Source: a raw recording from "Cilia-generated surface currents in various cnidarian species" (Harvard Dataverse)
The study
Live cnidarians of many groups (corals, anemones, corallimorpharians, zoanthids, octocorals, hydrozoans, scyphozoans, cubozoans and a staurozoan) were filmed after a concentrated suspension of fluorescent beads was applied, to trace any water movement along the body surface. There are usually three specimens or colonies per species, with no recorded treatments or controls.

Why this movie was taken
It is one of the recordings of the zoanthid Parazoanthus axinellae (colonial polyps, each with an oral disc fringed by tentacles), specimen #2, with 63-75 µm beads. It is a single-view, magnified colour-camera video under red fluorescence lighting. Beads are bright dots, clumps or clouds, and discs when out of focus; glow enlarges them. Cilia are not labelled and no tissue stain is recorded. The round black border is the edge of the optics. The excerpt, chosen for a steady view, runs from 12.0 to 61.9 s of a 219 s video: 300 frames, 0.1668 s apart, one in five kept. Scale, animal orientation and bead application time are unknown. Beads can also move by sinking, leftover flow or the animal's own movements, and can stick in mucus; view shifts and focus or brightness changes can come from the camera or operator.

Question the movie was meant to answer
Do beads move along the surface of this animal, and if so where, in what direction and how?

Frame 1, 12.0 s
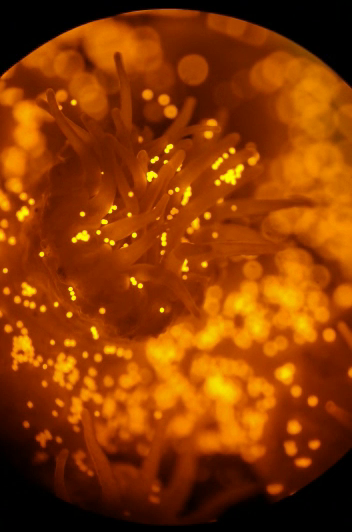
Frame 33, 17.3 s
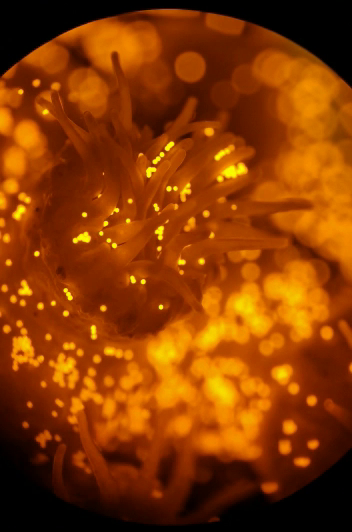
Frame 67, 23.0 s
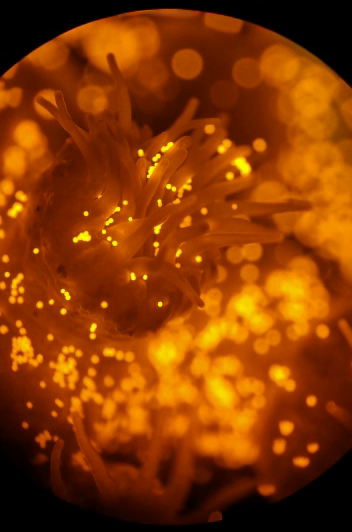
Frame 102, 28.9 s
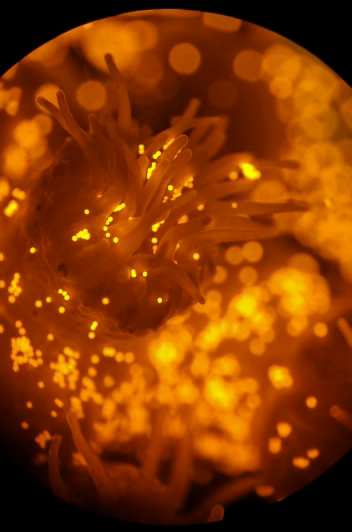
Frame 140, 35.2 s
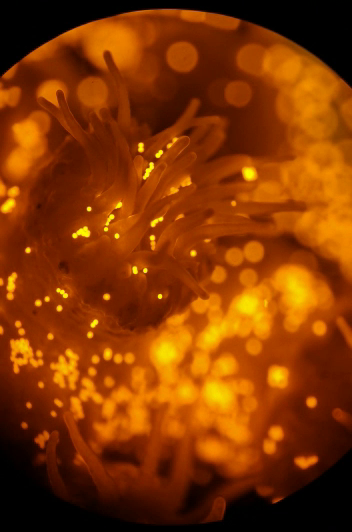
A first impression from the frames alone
Crevice closes over gathered beads, a possible capture site. Seen: the gap narrows to a crevice. About eight beads at or near it fall to two visible ones, and at around 44-48 s one bead moves in against lodged beads before being almost lost at about 51 s. Inference: tissue folding probably covers them, but loss of beads where beads also gather is what ingestion or packing into an oral groove would look like. The mouth cannot be located.

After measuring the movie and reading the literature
Tentacle bases close over beads beside a crevice
In one zoanthid polyp, a gap between tentacle bases narrows and all but two of the seven or eight beads around it drop out of view or shift away; the clearest loss is a bead cut off by a moving tissue edge, which is most simply tissue covering it, though swallowing was not ruled out.

The first reader's observation holds for one crevice in one polyp. A gap between tentacle bases narrows, and of seven or eight beads at or beside it, two are still visible there at the end and a third sits on the neighbouring tentacle base. One bead moves in from below, touches lodged beads at about 42-46 s and is lost by about 54 s; an earlier bead appears to take the same route.

What failed should come first. I tried to show that beads are simply carried by the tissue. One flow estimate fitted, but six further runs disagreed with each other and missed a control bead on open tissue by 6-12 px. So whether beads ride on the tissue or also slide over it is open. The entering bead also draws away from its neighbour, from 6.2 to 12.7 px. The gap does not reopen in the excerpt and I could not find the mouth, so the beads' final fate is untested.

What was seen favours covering. The measured bead shrinks to a sliver that stays bright while its area falls to under a third, as behind an advancing edge. A nearby bead keeps its size and the lower-left background stays still, so focus and camera movement do not explain it. Nor is disappearance special to the gap: three of three beads on the right, away from it, vanish too as tentacles shift. In both other specimens beads emerge from behind tentacles, and in one a whole group is covered. I did not follow any one bead through hiding and return, and neither movie shows a closing crevice.

Projection matters: this is a single view, so tissue passing in front of a bead and tissue closing around it look alike. The 50 s excerpt hides any later reopening, and keeping one frame in five is unlikely to matter for a movement lasting tens of seconds. Averaging three frames was used in some measurements, but the loss is visible in single frames.

The nearest paper opened is the study behind the dataset, which reports no surface-associated flows in Parazoanthus. I found no account of this covering in it. Microplastic work on a coral shows polyp retraction and some ingestion, so uptake is possible in principle.

My judgement: tissue hiding beads, about 80%; ingestion or oral packing, about 10%. The rest of the 219 s recording, or sections through the pharynx, would decide. The use of this finding is mainly as a caution: fewer visible beads on a moving polyp need not mean uptake.

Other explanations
1. Ingestion or packing into an oral groove, about 10%. For: two beads enter at the same end in sequence; the entering bead parts from its neighbour; an edge closing over a bead would look the same if this were a mouth. Against: no mouth identified; similar hiding away from the crevice (3 of 3 beads) and in another specimen; beads in other pits of this polyp stay put. 
2. Slow ciliary or mucus transport delivering beads to the gap, about 9%; it could also act together with covering. For: open-left bead moved 6-12 px more than the flow estimate. Against: that estimate is unreliable; the source paper states no surface-associated flows in Parazoanthus. 
3. Defocus, bleaching or camera shift, about 1%: neighbouring bead unchanged, background still, edge-cut sliver.

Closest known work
PMC13111671 (opened) is nearest: the study behind these recordings, reporting no surface flow in Parazoanthus. Same: beads adhering, no reported stream. Differs: it does not describe tissue closing over beads. PMC8795188 (opened in passages): Stylophora polyps retract more when exposed to microplastics or sediment, and ingest some microplastics; another animal, and no crevice event in the passages read. Left as new: only this one described instance, of an ordinary kind. Searches on zoanthid or Parazoanthus feeding gave nothing closer.

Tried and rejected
Optical-flow test of tissue carriage: one setting fitted, six further runs disagreed and failed on control beads, so it is withdrawn as support. Tracker positions for the entering bead after about frame 193: it jumped to a neighbour. Automatic dome edge: locked onto different edges. Kymograph: disc edge moves the same way as the bead, about 16 against 19 px, but read by eye and not proof that one carries the other. First specimen 3 emergence count: included glow, repeated with local background removed. Re-emergence at the crevice's upper end, frames 157-193: merged beads, undecided.

